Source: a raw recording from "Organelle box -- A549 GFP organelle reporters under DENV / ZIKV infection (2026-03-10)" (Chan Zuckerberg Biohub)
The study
Live A549 human lung adenocarcinoma cells, each well carrying one GFP-tagged organelle marker (NPM1, H2BC21, ACTB, SLC3A2 or G3BP1), were imaged in 3D every 6 h on a spinning-disk confocal in two uninfected wells, a dengue-infected well and a Zika-infected well.

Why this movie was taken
It is one of 16 H2BC21 fields from the dengue well (C2), in a collection that allows comparison with Zika (D2) and uninfected (A2, B2) fields; it was not chosen for what it shows. Two grey panels show the same field. Left: GFP-H2BC21, a chromatin marker, as a maximum projection that may not span the whole cell depth (gamma 0.7; the brightest parts can saturate). Right: label-free phase, one plane. There are 4 frames, at 0, 6, 12 and 18 h after the first; filming began a few hours after virus was added, and the dose is not given. Scale 0.353 µm per pixel. Contrast is fixed across the listed movies; bleaching, drift and focus are uncorrected. No channel reports which cells are infected, and cells can move, divide or detach unseen between frames. Fields of one well may overlap and are not independent replicates.

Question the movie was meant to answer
Over 18 h in a dengue-exposed well, do chromatin appearance, cell number or cell shape change, and does anything differ from uninfected or Zika fields?

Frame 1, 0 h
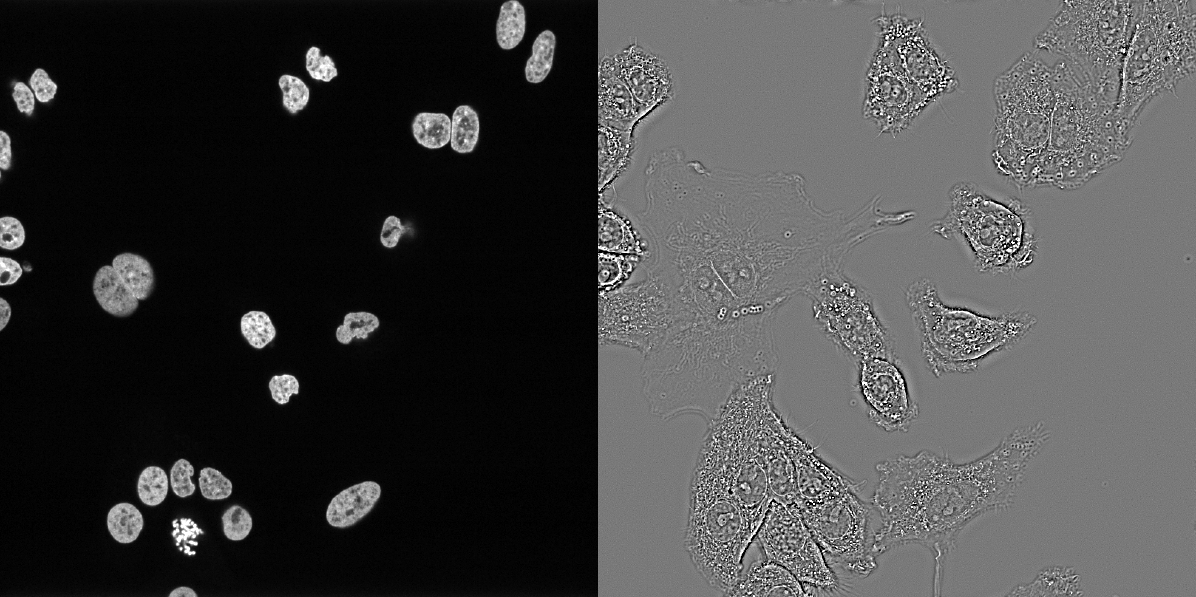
These A549 cells, an epithelial line from human lung adenocarcinoma, carry GFP on histone H2B. The marker reports how DNA is packed: moderately bright across interphase nuclei, dark where nucleoli exclude most chromatin, and intense when chromosomes condense for mitosis. Dengue, an RNA virus, replicates on remodelled ER membranes in the cytoplasm, although in other work its capsid and NS5 proteins also enter nuclei and capsid binds histones. Chromatin could therefore change directly, through stress or death, or through an altered cell cycle; nothing here identifies infected cells.

Most of the roughly 26 nuclei are in interphase, with intact outlines and nucleolar gaps, and their cells remain spread in islands or small groups with open substrate around them. One cell in the lower island is dividing: its chromosomes are separate, bright and not yet aligned, which suggests prometaphase. The population is already uneven. A very broad, thin cell appears to hold two large, pressed-together nuclei, perhaps from failed cytokinesis, though two closely apposed cells remain possible. Several compact cells have notched or lobed nuclei, and one nucleus has a faint haze beside it. Such irregularity is common in cancer lines, so without a pre-infection frame it cannot be attributed to dengue.

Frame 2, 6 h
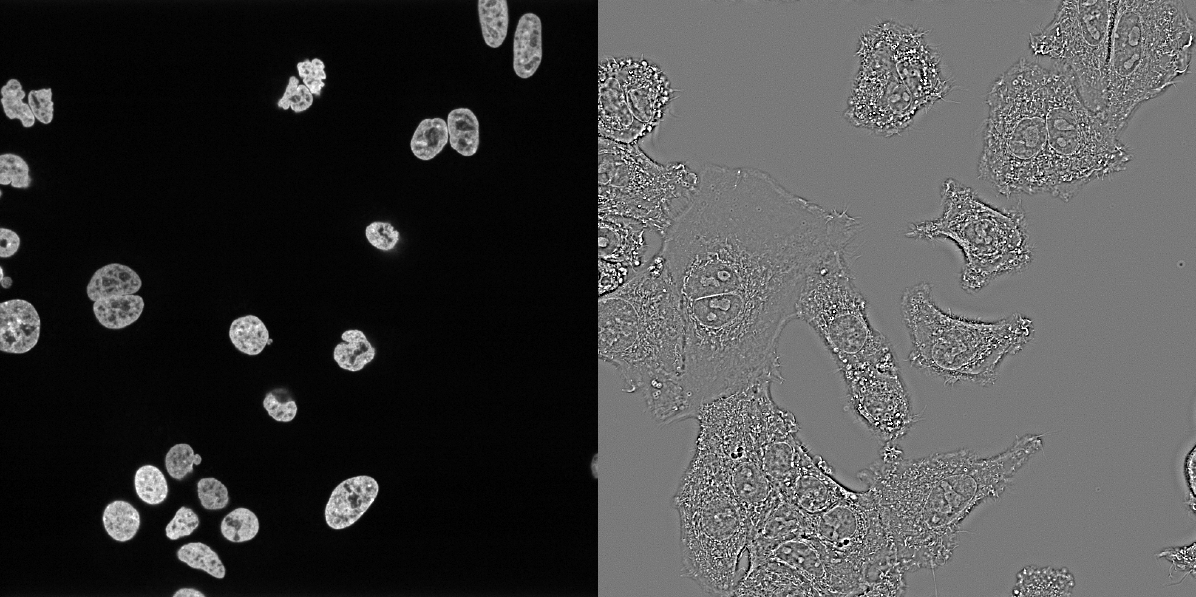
The dividing cell has probably finished mitosis: its condensed chromosomes are gone, and the lower island now holds two uneven nuclei there (about 105 and 145 µm²), with decondensed chromatin. Completing division within 6 h suggests a working spindle and checkpoint in that cell, whatever its infection status. Elsewhere the cells are growing or spreading: most nuclei that can be followed cover more area, many by 10 to 30%, and cells occupy about 53% of the field instead of 48%. Growth toward division or flattening on the substrate would both do this.

The large paired nuclei have turned together inside one broad cytoplasm, with no cell border extending beyond them, which strengthens the binucleate reading. Their nucleoli look sharper, but a focus difference could explain that.

Several nuclei have reshaped. Both compact pairs, one in the upper field and one at the left edge, are more lobed or angular, while a small body sits beside one central nucleus and a bud projects from one in the island. The nucleus below that central one is now deeply hollowed with a haze in the hollow, perhaps a real indentation or a part lying outside the imaged depth; the hazy nucleus of 0 h is rounder. Cytoskeletal squeezing, weak lamina or missegregated chromosomes could deform nuclei; dengue is only one possible contributor. No nucleus is clearly pyknotic or fragmented, and cells remain attached, so widespread death is not evident.

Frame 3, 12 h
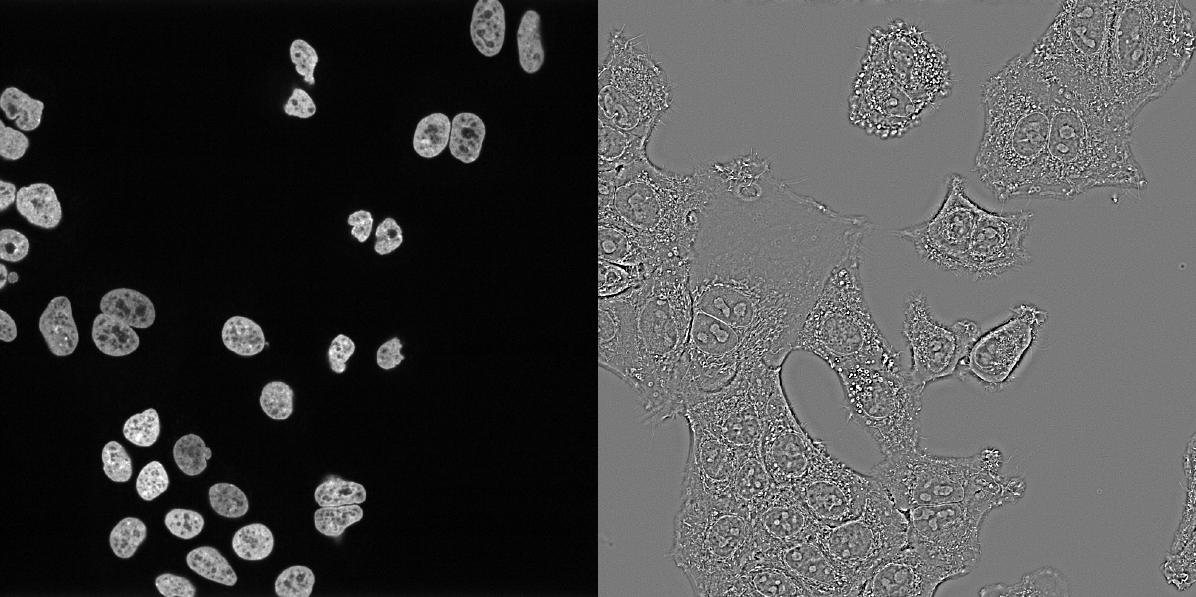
Division now dominates: three cells outside the crowded island each had one nucleus and are now represented by two smaller ones. Two, in the gap right of centre, seem to have split fully, with phase showing separate or touching daughter cells. The third, the spread cell beside the island, holds two flattened, tightly apposed nuclei, so recent division or failed cytokinesis both fit. Mitosis usually takes about an hour, which explains why condensed chromosomes went unseen. In the island, four nuclei stand where two did on the side facing open substrate, so two more divisions are likely there; a further nucleus at its lower margin and two at the left edge may simply have moved into view, since nuclei at that edge shifted inward. Overall the count rose from about 27 to 35. Cycling therefore continues in this well, without showing whether these particular cells are infected.

The deeply hollowed nucleus with haze is now rounded, arguing against irreversible collapse. The compact upper pair is also smoother and further apart, whereas small bodies and a bud persist beside other nuclei. The binucleate cell's nuclei have slid but remain together, undivided. Nucleolar gaps persist, with no clear pyknosis.

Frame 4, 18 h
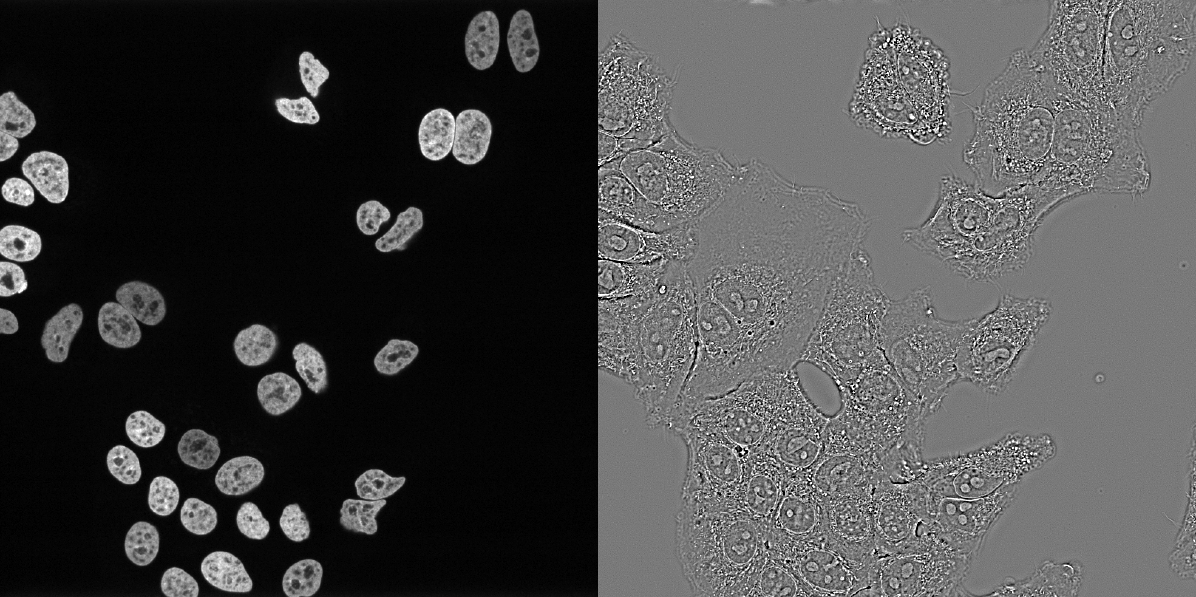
The cells now mostly grow and spread after the burst of division. Nuclear number rises only from about 35 to 36, the extra one probably from a division in the lower island, where two small nuclei replace one larger one. The four daughter nuclei in the gap have enlarged by about 35 to 65%, as expected in G1, though not all are smoother: one of the upper pair is now long and bent. Of the lower pair there, one daughter has flattened against its neighbours and its nucleus has moved toward theirs, while the open space in the sheet has shrunk. The border between the upper daughters is now hard to see, so their full separation is less secure.

The third pair's nuclei have become pointed along a newly elongated cell edge, suggesting cytoskeletal pulling. The bright line between them follows their touching envelopes, as it does in the binucleate cell, so two cells or one remains open. The budded nucleus has rounded up apart from a shallow bulge, and the central nucleus's small body is no longer visible. In the compact upper pair the lower nucleus has lengthened, but neither has shrunk. Both are brighter than at 12 h yet no brighter than at 0 h, and the spread pair beside them brightened at least as much, so this gives no good evidence of condensing chromatin. No nucleus is clearly fragmented.

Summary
A549 cells alternate between interphase, when H2B-marked chromatin fills the nucleus around dark nucleoli, and mitosis, when it condenses so that chromosomes can be separated. In other work, dengue replicates on ER membranes in the cytoplasm, but its capsid also enters nuclei and binds core histones, including H2B [PMC3164731]. At 0 h, about 26 nuclei were visible, almost all in interphase, with one cell in probable prometaphase. By 6 h its condensed chromosomes were gone and two uneven nuclei lay nearby, so it had probably divided, while most other nuclei had enlarged. Between 6 and 12 h, three single nuclei outside the crowded island were replaced by pairs, two more divisions were likely within it, and the count rose from about 27 to 35, partly perhaps by entry at the edges. By 18 h, with about 36 nuclei, daughter nuclei in the gap had enlarged, and cells had spread and joined neighbours, shrinking the open space. A large, probably binucleate cell stayed undivided throughout. Several nuclei became lobed, then smoothed; others became pointed or bent. No clear pyknosis or fragmentation appeared.

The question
Partly answered. Within this well, visible nuclei increased, mainly between 6 and 12 h, and cell cover rose from about 48 to 61% of the field. Chromatin changed with the cell cycle in the cell that left mitosis by 6 h. I saw no field-wide condensation, margination or loss of nucleolar gaps. Brightness changes in individual nuclei were not specific enough to show altered packing. Three uninfected fields and one Zika field also gained nuclei and cover over 18 h, and uninfected fields also contain mitoses, lobed nuclei and touching pairs. By approximate automated counts, nuclei rose about 1.3-fold here, 1.3- to 1.7-fold in the uninfected fields and 2-fold in the Zika field; a second dengue field changed little up to 12 h, but its focus was poor. This field therefore overlaps the controls, at their low end. Nuclear area rose here and not in the uninfected fields, but many nuclei there drifted out of the imaged depth, so that comparison is unreliable. With one or two fields from most wells and infected cells unmarked, no dengue effect is shown and a modest one is not excluded.

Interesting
1. The large paired nuclei stay together for 18 h, turning and sliding inside one broad cytoplasm while neighbours divide. This could be cell-cycle arrest after failed cytokinesis, or simply a long cycle. A second touching pair in the upper group of spread cells also stays together, and a similar pair persists for 18 h in an uninfected field, so infection is not needed to explain it. Binucleation is fairly likely; arrest is uncertain. A membrane marker, DNA content, p21 staining and longer filming would test it.

2. Nuclear deformation often seems reversible: the hollowed nucleus seen at 6 h is round by 12 h, and the budded island nucleus is rounder by 18 h. Changing cytoskeletal load is a plausible cause, though rotation could hide a bud and the haze in the hollow could be a part of the nucleus outside the imaged depth. Confidence is low to moderate. Lamin and actin imaging every few minutes through the full depth, with myosin inhibition, would test this.

3. The compact upper pair remains isolated and granular, with a beaded rim at 12 and 18 h, while most other cells spread. This could reflect stress, infection or poor adhesion, but compact pairs also persist in an uninfected field, and these nuclei end no brighter than they began. Confidence that dengue is involved is low. Dengue NS3 or double-stranded RNA staining, a viability dye and full 3D volumes would separate these.

